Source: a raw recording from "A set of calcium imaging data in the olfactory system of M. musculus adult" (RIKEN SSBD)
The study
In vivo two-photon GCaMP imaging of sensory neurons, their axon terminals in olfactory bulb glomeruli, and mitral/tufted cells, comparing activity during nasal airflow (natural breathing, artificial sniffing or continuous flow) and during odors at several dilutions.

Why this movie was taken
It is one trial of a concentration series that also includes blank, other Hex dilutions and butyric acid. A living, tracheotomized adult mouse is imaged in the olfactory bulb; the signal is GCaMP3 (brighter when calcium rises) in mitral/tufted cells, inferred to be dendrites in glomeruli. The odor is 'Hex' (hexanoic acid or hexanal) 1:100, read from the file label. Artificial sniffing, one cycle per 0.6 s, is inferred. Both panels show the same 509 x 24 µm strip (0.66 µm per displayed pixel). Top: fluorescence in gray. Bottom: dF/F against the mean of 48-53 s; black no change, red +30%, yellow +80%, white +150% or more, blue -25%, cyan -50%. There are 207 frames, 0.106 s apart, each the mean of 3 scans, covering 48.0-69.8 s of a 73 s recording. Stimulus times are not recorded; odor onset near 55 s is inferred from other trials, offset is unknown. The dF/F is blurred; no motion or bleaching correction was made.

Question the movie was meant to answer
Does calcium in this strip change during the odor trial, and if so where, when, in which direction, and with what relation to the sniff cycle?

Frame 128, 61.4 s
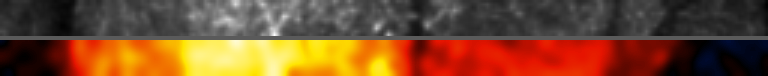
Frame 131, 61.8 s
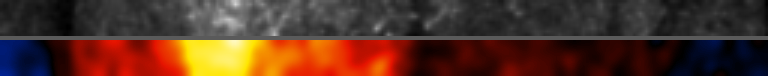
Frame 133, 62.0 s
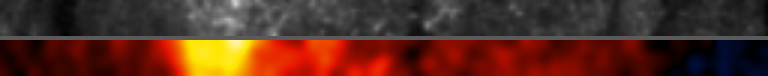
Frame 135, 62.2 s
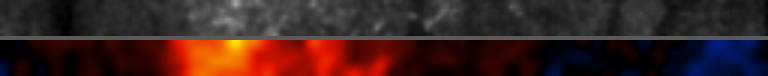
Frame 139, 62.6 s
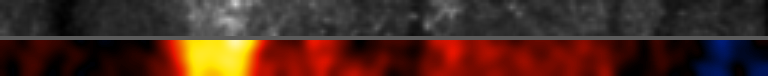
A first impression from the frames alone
Sniff-locked swing stays nearly the same size after the presumed odor offset, while the steady calcium level beneath it collapses. Late in the plateau the first domain moved between about +110-115% and +160%. After the offset it moved between about +45% and +95% (65-66.6 s), then between about +35% and +70-80% (67.9-69.6 s). The swing therefore stays about 40-50% while the pedestal loses more than half its height. A simple fade of residual odor would be expected to shrink both together. This suggests two separable drives: a tonic odor-dependent one and a phasic sniff-locked one that survives. The phasic part could be airflow drive sensitized by recent odor, trace odor at a near-saturated receptor, or a local circuit that regenerates each burst. GCaMP3 nonlinearity near the top of its range could compress the plateau swing and imitate this. The two-drive reading is inference.

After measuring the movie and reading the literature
Steady sniff swing needs no second odor drive
In three of three hex-odor trials from one mouse, one unit of the olfactory bulb keeps pulsing with each sniff after the odor while its average calcium falls, and one fading sniff-driven input read through a saturating calcium signal fits this without a second, steady odor drive; what switches at the end of the odor is pulse timing.

In this strip of olfactory bulb, several units (presumed glomeruli) light up to the odor and fall silent within about a second when it ends. One, about 40 µm wide, keeps pulsing with each artificial sniff. The first reader noticed that these pulses stay nearly as tall as during the odor while the level beneath them falls, and proposed two drives: a tonic odor drive that stops and a phasic sniff drive that survives.

The tests that would settle the cause cannot be run here: airflow was not stopped, sensory axons were not imaged in this strip, and GCaMP3 was not calibrated.

The constant swing is real, in 3 of 3 Hex trials. At 1:100 it is 1.05 late in the odor, 1.05 just after, and 0.78 eight seconds later, while the mean falls from 2.16 to 0.98. The blank lacks it. It is not motion: the adjacent unit has a post-odor swing of 0.04. Frame averaging lowers swings about 5% in every epoch alike.

A drop at offset is absent in 3 of 3. The mean was already sliding, and lines from either side meet without a downward step (1.66 against 1.83; 1.65 against 1.62; 1.64 against 1.92).

Nor does the swing need its own drive. Neighboring signals decay over 0.35-0.64 s, about one sniff, so pulses pile into a pedestal. If fluorescence also saturates, a strong drive gives compressed swings on a high pedestal, a moderate one full swings on a lower one. This beats a linear two-drive model in 3 of 3 trials, and adding a tonic drive improves none of 3; simulated tonic drives were detected in 8 of 9 controls. Against this, one of three trials favors a tonic term when the cycle at offset is included, predictions across epochs miss by up to 0.14, and autocorrelated residuals inflate the margins. Indicator and neural saturation are not separated.

What changes sharply is timing. In 3 of 3 the pulses move 65-82 ms later and settle within 2-12 degrees of the pre-odor phase; outer regions move 3-14 degrees. Trace odor, a raised airflow response or a bulb after-discharge could each do this. After butyric acid, this unit and the next also rise late, weakly, with the sniff, which speaks against trace odor alone.

The likely source (Iwata et al. 2017, inferred) was not readable. Summed sniff transients (PMC3610170) and activity outlasting odor (PMC13066794) are known. The two-drive inference is unsupported; the phase step is the part worth keeping, in one unit of one mouse.

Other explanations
1. Tonic odor drive removed at offset plus surviving phasic drive (the reader's reading), about 12%. For: swing barely changes while the mean falls; AIC -7 in 1 of 3 trials when the offset cycle is included; the control misses a tonic drive in 1 of 9 cases. Against: no drop in mean at offset in 3 of 3; tonic term unneeded in 3 of 3 without the offset cycle.
2. Source of the surviving drive (separate question, all inference).
(a) Trace odor acting on a sensitive receptor, about 45%. For: this domain responds earliest to Hex (first reader's frames 67-68); weaker odor is expected to act later. Against: equal tails at labelled 1:100, 1:300 and 1:2700 (mean 0.98-0.99 at 67.3-69.7 s), although plateaus are equally alike, so delivered doses are unverified. Also against: after butyric acid this and the next domain rise, sniff-locked, only after offset (next domain mean about 0.4 to 0.95), so such activity need not track the driving odor.
(b) Resting airflow response amplified about 5x after odor, about 30%. For: return to about the resting phase. Against: untested without airflow; neighbors do not do it after Hex; phase after 1:2700 is 12 deg earlier than before.
(c) Sniff-gated after-discharge or rebound in the bulb, about 25%. For: the butyric late rise. Untested.
3. Motion, focus or bleaching, under 2%: adjacent domain has swing 0.04.
4. Display clipping, rejected.

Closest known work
Nearest opened: PMC3610170 (passages read). GCaMP2 mitral/tufted glomerular signals predicted by summing sniff-triggered responses with a habituating amplitude. Same: pedestal from summed sniff transients with fading amplitude. Left as new, in the passages read: saturation making the swing look constant, and a phase step at offset while the same unit stays active.
PMC13066794 (passages read): mitral/tufted glomerular activity lasting up to tens of seconds after odor, largely in different, anticorrelated glomeruli. Differs: here the same unit stays active and sniff phase is resolved. Its OFF responses resemble the late rise after butyric acid here.
PMC6175855 (passages read): neuropil off-decay about 0.46 s; many interneuron and a few mitral signals outlast stimulation. Differs: 3-6 Hz imaging, no sniff phase.
PMC7378796 (passages read): sniff locking with calcium lag. No post-odor result seen.
PMC4672005 (passages read): relative response latency compared across concentrations, positive values meaning later at lower concentration. Spikes, awake mice.
PMC4585128 (abstract opening only): habituation of glomerular responses.

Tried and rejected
- Clipping, drift, focus and bleaching as causes.
- Projection, averaging or excerpt: each frame averages 3 scans (0.106 s), which by calculation lowers a 1.67 Hz swing about 5% equally in all epochs and cannot step its phase; the color panel's blur is not in the gray trace. Black level removed in the gray panel scales dF/F about 1.9x but linearly. The excerpt ends at 69.8 s, so the end of the tail is unseen.
- Duplicate recordings: pre-odor residuals of Hex trials correlate only -0.18 to 0.22.
- Strict proportional fade and strict constant swing fit worse than saturation; linear one- and two-drive models fit worse in 3 of 3.
- Single drive with no phase step: rms 0.19-0.21 against 0.14-0.16.
- Pump timing as cause of the phase step: outer regions shift 3-14 deg.
- Dilution as a test of residual odor: uninformative, as plateaus are nearly equal at all labels.
- Went against my reading: tonic term helps 1 of 3 trials with the offset cycle in; epoch-to-epoch prediction misses by up to 0.14; one of nine positive controls failed.

